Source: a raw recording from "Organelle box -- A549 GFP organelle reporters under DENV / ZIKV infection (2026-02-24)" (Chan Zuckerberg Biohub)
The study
Live A549 human lung adenocarcinoma cells, each well carrying one GFP-tagged organelle marker (MAP4, TOMM70, VPS35, ATG101, RAB11A or PEX3), were imaged in 3D every 6 hours on a spinning-disk confocal, in two uninfected replicate wells, one Dengue-virus well and one Zika-virus well. The collection allows organelle markers to be compared across these conditions.

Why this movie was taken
It is one uninfected control field, from well A5. Left: GFP-tagged RAB11A, a marker for recycling endosomes, as the archive's maximum projection, which may not span the cells' whole depth. Right: label-free phase, reconstructed from brightfield, one plane of the same field. Scale 0.352 µm per pixel. There are only 4 frames, at 0, 6, 12 and 18 h after the first; cells can move, divide or detach unseen between them. GFP is shown at gamma 0.7 with fixed contrast, reduced in size, and the brightest parts can saturate. Bleaching, drift and focus are not corrected. Predicted nucleus and membrane channels are not shown. Fields of one well may overlap and are not independent replicates.

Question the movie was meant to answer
How do the RAB11A signal and the cells' number, shape and arrangement look over 18 h without added virus, as a baseline for the infected wells?

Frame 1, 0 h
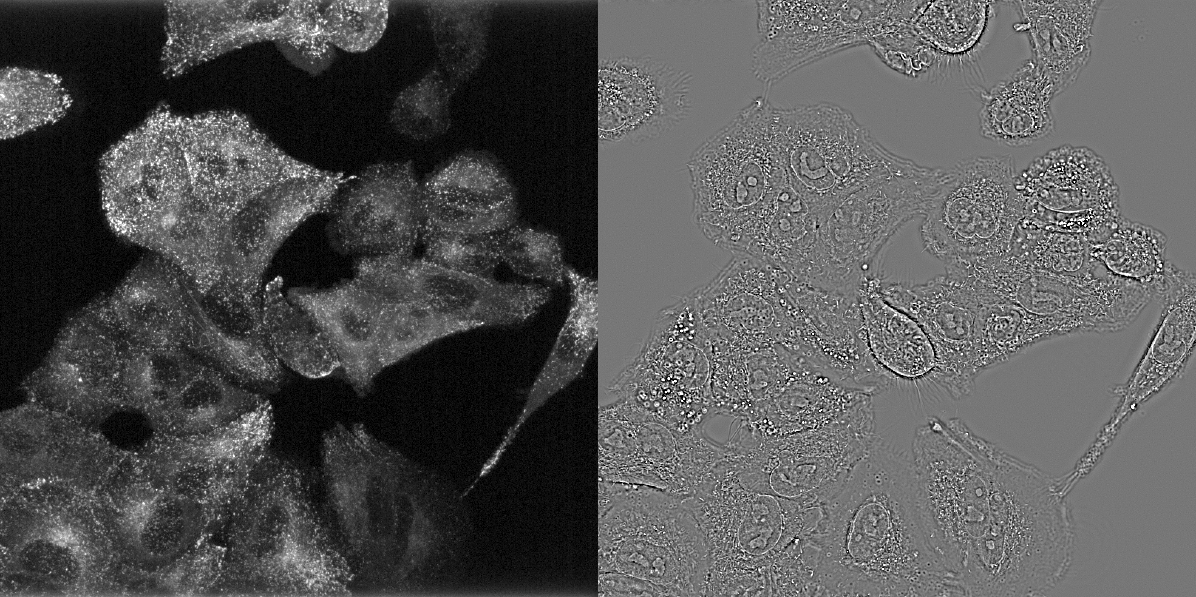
A549 cells, derived from an alveolar-type lung carcinoma, here form loose epithelial islands with free substrate still between them. Their recycling system returns internalised receptors, integrins and membrane to the surface. From other work, GTP-bound RAB11A on recycling endosomes recruits effectors that link these carriers to motors and to the exocytosis machinery, while a GDP-bound pool stays cytosolic. This uninfected well asks how much that system and the cell population vary without added virus.

At the start the recycling compartment is largely dispersed: GFP-RAB11A marks many small puncta through the cytoplasm, with nuclei mostly darker. In the brightest island, puncta crowd along free margins and at a pointed tip, consistent with carriers gathering near the surface. Several cells lower down instead concentrate signal beside the nucleus, probably the pericentrosomal recycling compartment, and one contains fine curved threads that may be tubular endosomes. The haze between puncta could be cytosolic RAB11A or unresolved vesicles. Brightness differs strongly between neighbours, probably reflecting unequal expression.

Phase shows mostly spread, attached cells with clear nuclei and nucleoli and varied granule loads. A few rounder cells are fringed by fine fibres, probably retraction fibres left as their edges withdrew, and one elongated cell carries RAB11A puncta out to its thin tail.

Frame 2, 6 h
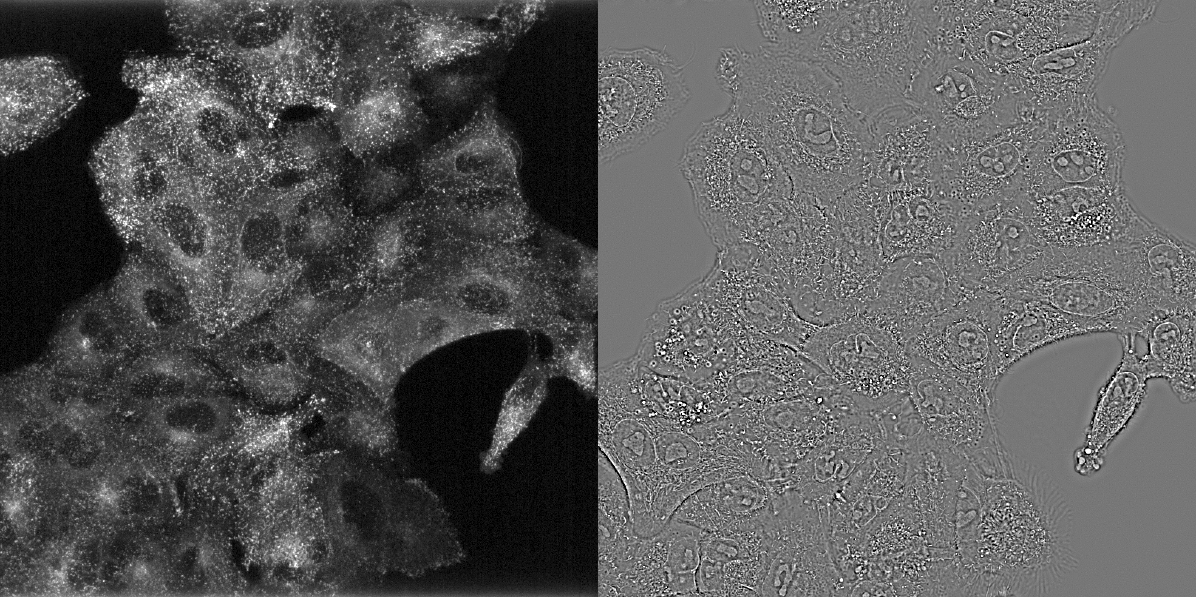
The islands have merged into one connected sheet, closing the gaps between them, while wide bays of free substrate remain beside the left cell, at the upper right and at the lower right. Cell cover rises from about 60% to about 76% of the field. Phase shows broad, flattened cells meeting where gaps lay, and roughly 43 nuclei in view against 35. A549 cells in other work divide about every 21 h (PMC4964947), which predicts about a fifth more cells in 6 h, so division could supply most of the extra nuclei and migration from beyond the field the rest; no division or crossing was caught. Closing the gaps still requires cells to spread and move. The lower-right bay has a smooth, concave edge, perhaps under contractile tension, and a spindle-shaped cell, possibly the earlier elongated one, now shortened, projects into it.

RAB11A remains mainly on dispersed puncta, with no field-wide collapse or loss. The bright cells have stayed bright beside dim neighbours, and their densest clusters border a small remaining gap, consistent with carriers gathering at free margins. Other cells hold a compact juxtanuclear focus. Nuclei stand out darker in several cells, probably because flattening leaves less cytoplasm above and below them.

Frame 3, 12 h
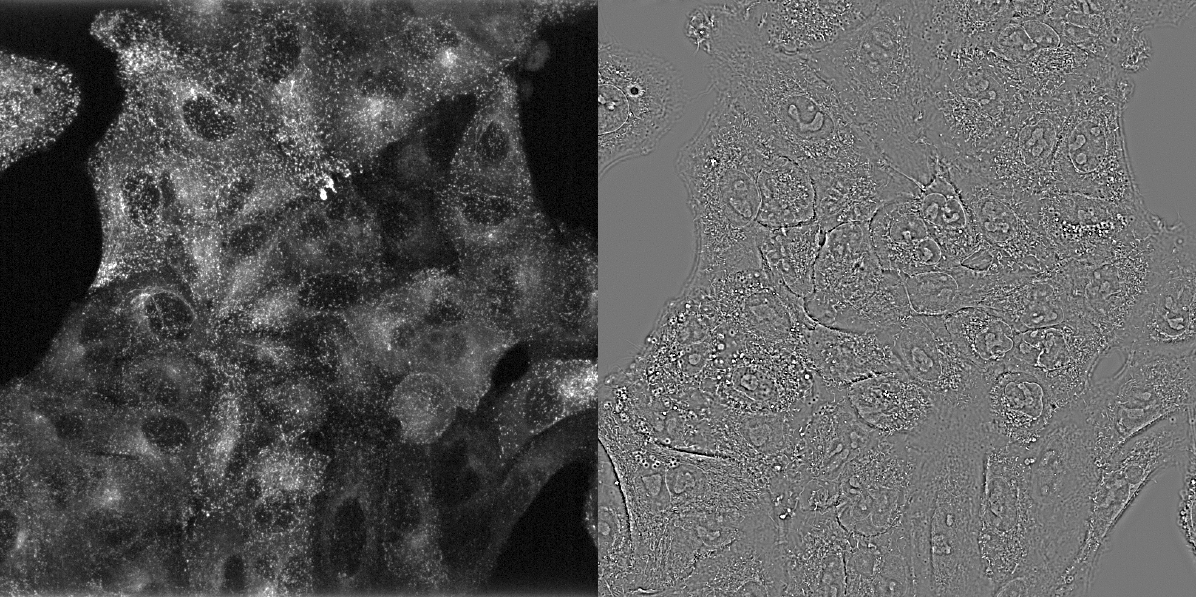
The sheet has closed most of the large gap at the lower right, and cells cover about 86% of the field: they now occupy the gap's former centre, leaving a small oval opening and free substrate farther along the margin. Long, dim-RAB11A cells stretch across part of this space, so spreading and crawling by border cells probably did much of the work, with division possibly adding cells. The spindle-shaped cell can no longer be identified; it may have flattened into the sheet, moved or detached. One round cell beside the former gap still shows a nucleus and nucleoli in phase, so it is probably poorly spread rather than in mitosis.

RAB11A remains on scattered puncta, with compact juxtanuclear foci in some cells. In another cell, several fine RAB11A threads arch around the nucleus from a bright patch at one side, an array not seen there at 6 h; tubular endosomes or carriers aligned on microtubules could produce it. Crowding along the upper-left free margin has thinned, while the brightest clumps now lie inside the sheet, where phase shows spiky cell borders. Free edges are therefore not the only places carriers collect. Some GFP-dark patches are covered by cells in phase, supporting uneven expression.

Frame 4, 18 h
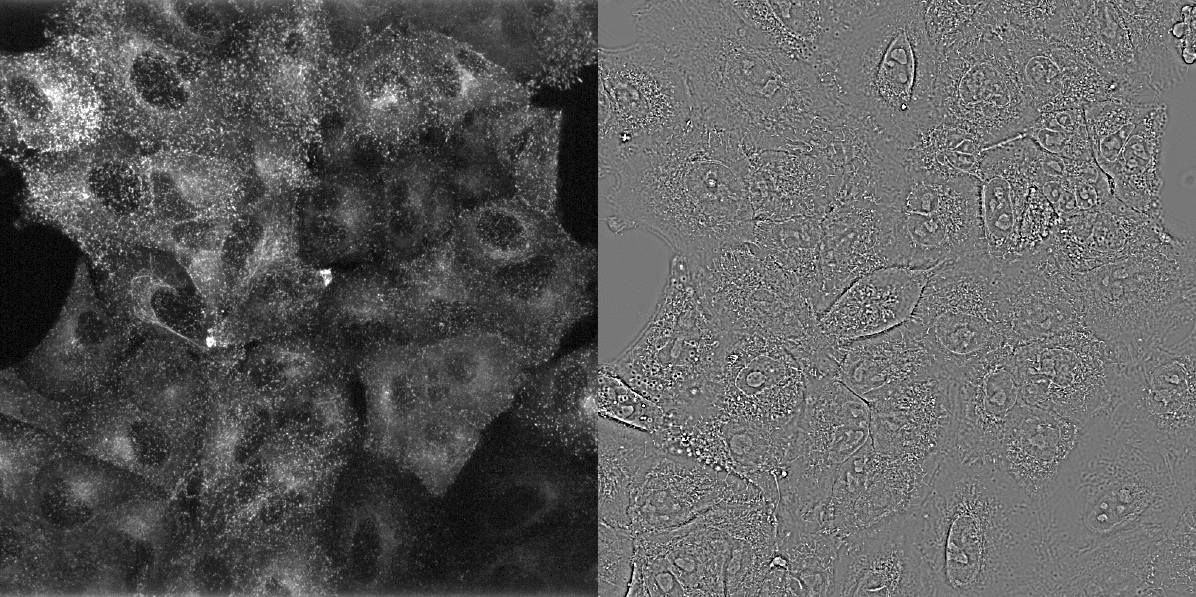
The sheet keeps sealing its gaps, and cells now cover about 95% of the field. The bright cell that stood apart at the left has joined the island, leaving a smaller notch. Cells have moved over the site of the small oval opening, but a narrow slit beside it, at the field edge, remains free. Toward the lower right, phase shows very thin, spread cells on formerly free substrate, although they barely register in GFP-RAB11A. Crawling and spreading probably explain most of this. Division probably also contributed: beside the upper-right margin, a tight group of small nuclei, some paired and most about 40–100 µm², occupies a place that held a few large ones of about 145–215 µm² at 12 h. Crowding or multinucleate cells could also produce this, and no mitotic figure is evident. A cluster of refractile blebs at the upper-right field edge may be a dying cell.

RAB11A stays mainly punctate, with bright and dim cells still side by side. In apparently the same cell that held the thread array, near the notch, the threads now curve along one side of the nucleus and converge toward a bright clump. This clump and another lie near opposite tips of a sharply outlined, spindle-shaped cell, possibly marking local carrier accumulation or thick, folded membrane. Uninfected cells can therefore show such threads and clumps, so neither alone indicates infection.

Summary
A549 cells recycle receptors, adhesion molecules and membrane through RAB11A endosomes, which in other work carry cargo mainly along microtubules, and also along actin, toward the cell surface (PMC5599730). At 0 h the cells formed loose islands covering about 60% of the field, with RAB11A mostly on dispersed puncta, some crowded at free margins and some gathered beside nuclei. By 6 h the islands had merged into one connected sheet of flattened cells with more nuclei in view, covering about 76%. By 12 h (about 86%) the sheet had covered most of the large lower-right gap, and by 18 h (about 95%) the bright cell at the left had joined it and thin, RAB11A-dim cells occupied more substrate. Spreading and crawling probably drove the closure; a group of small nuclei at 18 h suggests that division added cells unseen. Throughout, RAB11A stayed largely punctate and varied strongly between neighbours. Compact juxtanuclear foci persisted in some cells. A few threads were present at 0 h, and a few intense clumps and one curved thread array, seen at 12 and 18 h, appeared within the sheet.

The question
The movie answers this partly. Without added virus, RAB11A kept a mixed pattern of puncta, juxtanuclear foci and diffuse haze in all four frames, with no field-wide collapse or loss; average signal over cell-covered area fell by only about a tenth. In other work, uninfected A549 cells carrying Rab11A-GFP show the same mix of scattered foci and a juxtanuclear concentration (PMC5599730). The cells went from islands to a near-confluent sheet, gaining cover in every interval, and became flatter, with more nuclei in view between 0 and 6 h. Another field of this well and two fields of the second uninfected well filled in similarly, so infected wells should be compared at matched density and time. The movie cannot give division, death or migration rates, because six-hour gaps hide these events and cells enter the field. Bleaching, focus and unequal expression limit intensity comparisons, and one field alone cannot show well-to-well variation.

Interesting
1. Intense RAB11A clumps border a small gap at 6 h, lie at a spiky cell junction at 12 h, and sit near opposite tips of a spindle-shaped cell at 18 h. Similar clumps mark the tips of contracted cells in other uninfected fields. They could be carriers delivered to contracting edges, or folded membrane; I am moderately confident of the location, not the cause. Faster 3D imaging with membrane and actin labels would distinguish these.

2. RAB11A threads arch around one nucleus at 12 h and, in apparently the same cell, curve along it toward a clump at 18 h. They could be tubular endosomes or vesicles aligned on microtubules; the array is clear, its identity uncertain. Co-labelling tubulin and briefly applying nocodazole, which shifts Rab11A away from the perinuclear region in A549 cells (PMC5599730), would test this.

3. Thin cells on newly covered substrate carry little RAB11A signal at 12 and 18 h. Low expression, thinness or incomplete depth sampling could explain it, and a link to spreading is only a guess. Measuring GFP per cell volume, with endogenous RAB11A staining, and tracking migration would test it.

